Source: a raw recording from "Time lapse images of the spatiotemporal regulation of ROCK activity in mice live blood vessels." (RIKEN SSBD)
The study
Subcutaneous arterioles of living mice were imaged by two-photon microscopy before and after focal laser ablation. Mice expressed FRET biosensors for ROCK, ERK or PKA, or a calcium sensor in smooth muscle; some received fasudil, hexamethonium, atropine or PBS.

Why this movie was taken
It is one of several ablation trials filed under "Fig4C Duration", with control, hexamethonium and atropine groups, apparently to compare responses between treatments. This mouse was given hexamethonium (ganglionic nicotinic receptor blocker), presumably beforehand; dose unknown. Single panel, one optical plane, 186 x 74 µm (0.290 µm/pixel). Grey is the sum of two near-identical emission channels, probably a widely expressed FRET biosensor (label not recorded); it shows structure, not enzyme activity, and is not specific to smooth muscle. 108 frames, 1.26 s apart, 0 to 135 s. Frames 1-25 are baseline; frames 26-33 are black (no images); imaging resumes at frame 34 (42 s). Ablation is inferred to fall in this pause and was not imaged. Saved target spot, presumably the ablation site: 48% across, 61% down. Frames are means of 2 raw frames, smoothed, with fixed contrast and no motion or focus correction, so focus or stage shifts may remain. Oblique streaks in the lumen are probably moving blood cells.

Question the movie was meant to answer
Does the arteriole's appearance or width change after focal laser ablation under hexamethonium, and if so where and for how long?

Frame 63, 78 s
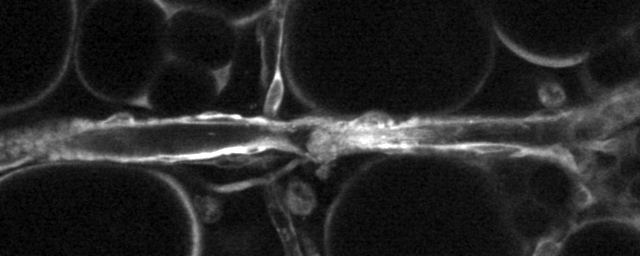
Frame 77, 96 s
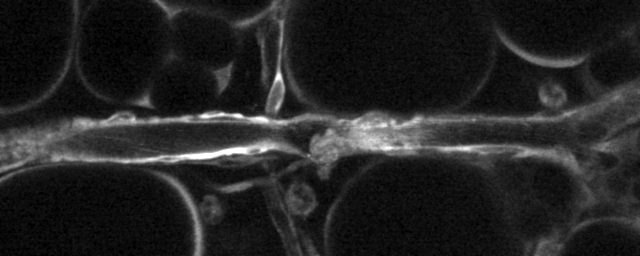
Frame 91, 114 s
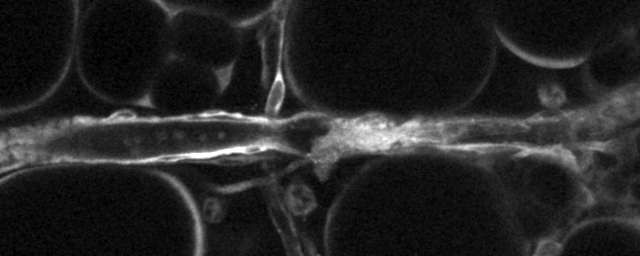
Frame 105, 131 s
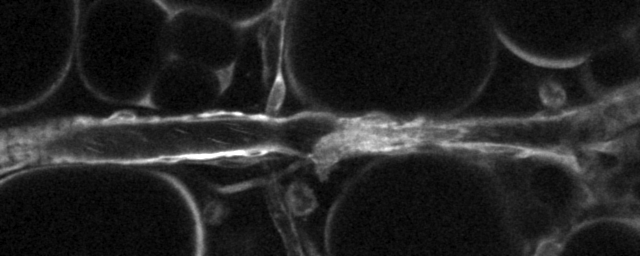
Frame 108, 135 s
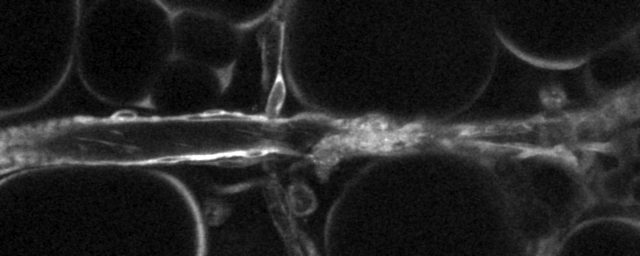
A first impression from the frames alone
The tightest point is a neck beside the wound; the wall facing the wound bows outward. Seen: from about 85 s to the end, the opposite wall dips inward at the neck, where the lumen is about 6 µm wide. It then bows outward just before the plug, leaving a pocket wider than the neck. The bowed wall is thin, dim and smooth, and its baseline beads do not return. My notes called the segment beside the wound simply the last to relax and did not separate these two parts. Inference: smooth muscle cells wrap the vessel, so ablating one wall could cut or disable the same hoops that run opposite it. The wall there would then yield to pressure while intact neighbours clench as a ring. Wound closure would depend on sphincters flanking a paralysed band, with the plug filling the gap. Alternatives are an oblique plane, or platelets and debris propping the wall outward.

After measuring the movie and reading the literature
Injured vessel is tightest beside its wound
In one living mouse artery wounded by laser on one side, the vessel stayed tightest about 8 micrometres beside the wound while the facing wall relaxed and dimmed; three of five other trials showed a similar shape at some time, but only one also showed the dimming.

The tests that would prove a paralysed band, a z-stack and a muscle-specific membrane or calcium signal, do not exist in these files. What follows is geometry and brightness in one plane.

A laser wound on the lower wall of this arteriole is followed by spasm, plugging and reopening. The first reader said the tightest point lies beside the wound and the facing wall bows outward. In this movie that is right. The lumen is an even 10-11 um at baseline; in frames 68-76 it is 4.7 um at a neck 8 um left of the target, but 9.1 um level with the target and 8.8 um further left. The facing wall loses its beads (contrast 0.26 to 0.08; left wall unchanged) and about half its brightness relative to the left wall.

Two corrections apply. The bow is only relative: the facing wall ends 0.4-0.8 um inside its baseline while the neck wall is still 2.1-2.3 um in. And the cavity is visible by 49-52 s, not first at 85 s.

Muscle failure opposite the wound is one reading. The dimming comes after the shot, in frames 58-70, as leaking cells might show. But the facing wall first moved in 3.5 um, so it was not inert unless drawn in passively, and the dimming spills into the neck. Simple tethering explains half the pocket: the wound edge stays at its original height while neighbours move in, and other wounds are drawn into tents. Tilt or focus in a single plane could exaggerate the neck and the dimming; averaging is unlikely to, since single frames show the shape.

Three of five other movies show a similar shape at some time, but only one, an untreated control, also shows a dim facing wall, and its plane shifted. Atropine shows the shape for about 6 s; later its facing wall is inward and brighter. A second hexamethonium vessel has a neck 12-17 um off the wound, yet its wall dims at the neck and not opposite the wound. Another control is contrary: its lumen is narrowest at or next to the wound with the facing wall pushed in. The last shows no pocket by eye. Counting this movie, the shape appears in 4 of 6 and the full pattern in 2 of 6.

The nearest paper opened reports that capillary segments losing pericytes dilate while upstream vessels constrict. What is left as new is the side-by-side shape within one wounded arteriole over seconds. Its cause, and any role in closing the wound, are untested.

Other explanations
1. Tethering of the wounded wall (~30% as main cause; probably contributes in most). The wound edge stays at y~155, its baseline height, through spasm; in 4c, 190209_3b and 190429_2a the wound is drawn into a tent as the neighbouring wall moves in. Explains the wound-side half of the pocket. Does not by itself explain a bowed or dim facing wall.
2. Single-plane geometry or focus (~18%). Haze in the neck lumen (97-131 against 32-52 in the pocket) and en-face muscle at both vessel ends suggest partly oblique cutting; tilt could dim the facing wall. Against: stable surroundings; similar shape in other vessels. Not decidable without z.
3. Relaxation of intact muscle by endothelial or platelet signals, or uneven contraction near the capillary above the neck (~10%). Untested; needs a calcium or ROCK readout.
4. Plug propping the wall out (~2%): at x=290-310 a dark lumen lies between wall and plug, with blood streaks reaching it. Plug does touch the wall at x>=325.

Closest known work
Nearest: PMC11406265 (opened, passages): two-photon laser injury of brain capillaries; segments that lost pericyte cover dilated to 117.5% of baseline, and upstream vessels constricted within 10 min, proposed to limit bleeding. Same: local widening after mural cell loss, with constriction elsewhere. Left as new: the shape within one arteriole over seconds, with the wall facing a one-sided wound relaxing while a neck ~8 um away stays tight; the mechanism is not shown here.
PMC8445961 (opened, passages): thrombus architecture in mouse jugular vein punctures; passages found say nothing of wall shape.
PMC3197572 (opened, passages): femtosecond rupture of penetrating arterioles at the lumen edge; passages returned concern bleeding and blood flow.
PMC7383902 (opened, passages): biosensor review; no arteriole ablation in the passages found.
PMC9481242 and PMC4188025 (not opened, abstracts): optogenetic constriction; smooth muscle calcium. Neither abstract reports a focal wound.

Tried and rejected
Stage drift: <=1.5 px vertical in upper tissue. Pre-existing neck: none at baseline. Shot bleaching: unlikely, not dim at frame 34. Bulging past baseline: not found. Onset at 85 s: rejected. Hexamethonium-specific effect: not supported, since an untreated control shows it. Flanking sphincters on both sides: not demonstrable here, as the right flank is filled by plug. Dimming as a general feature: rejected, 1 of 5 others. Traces in 190429_2a locked onto saturated tissue in a check and were discarded; a check edge values used with caution. Widths through plug in 4b are unreliable.

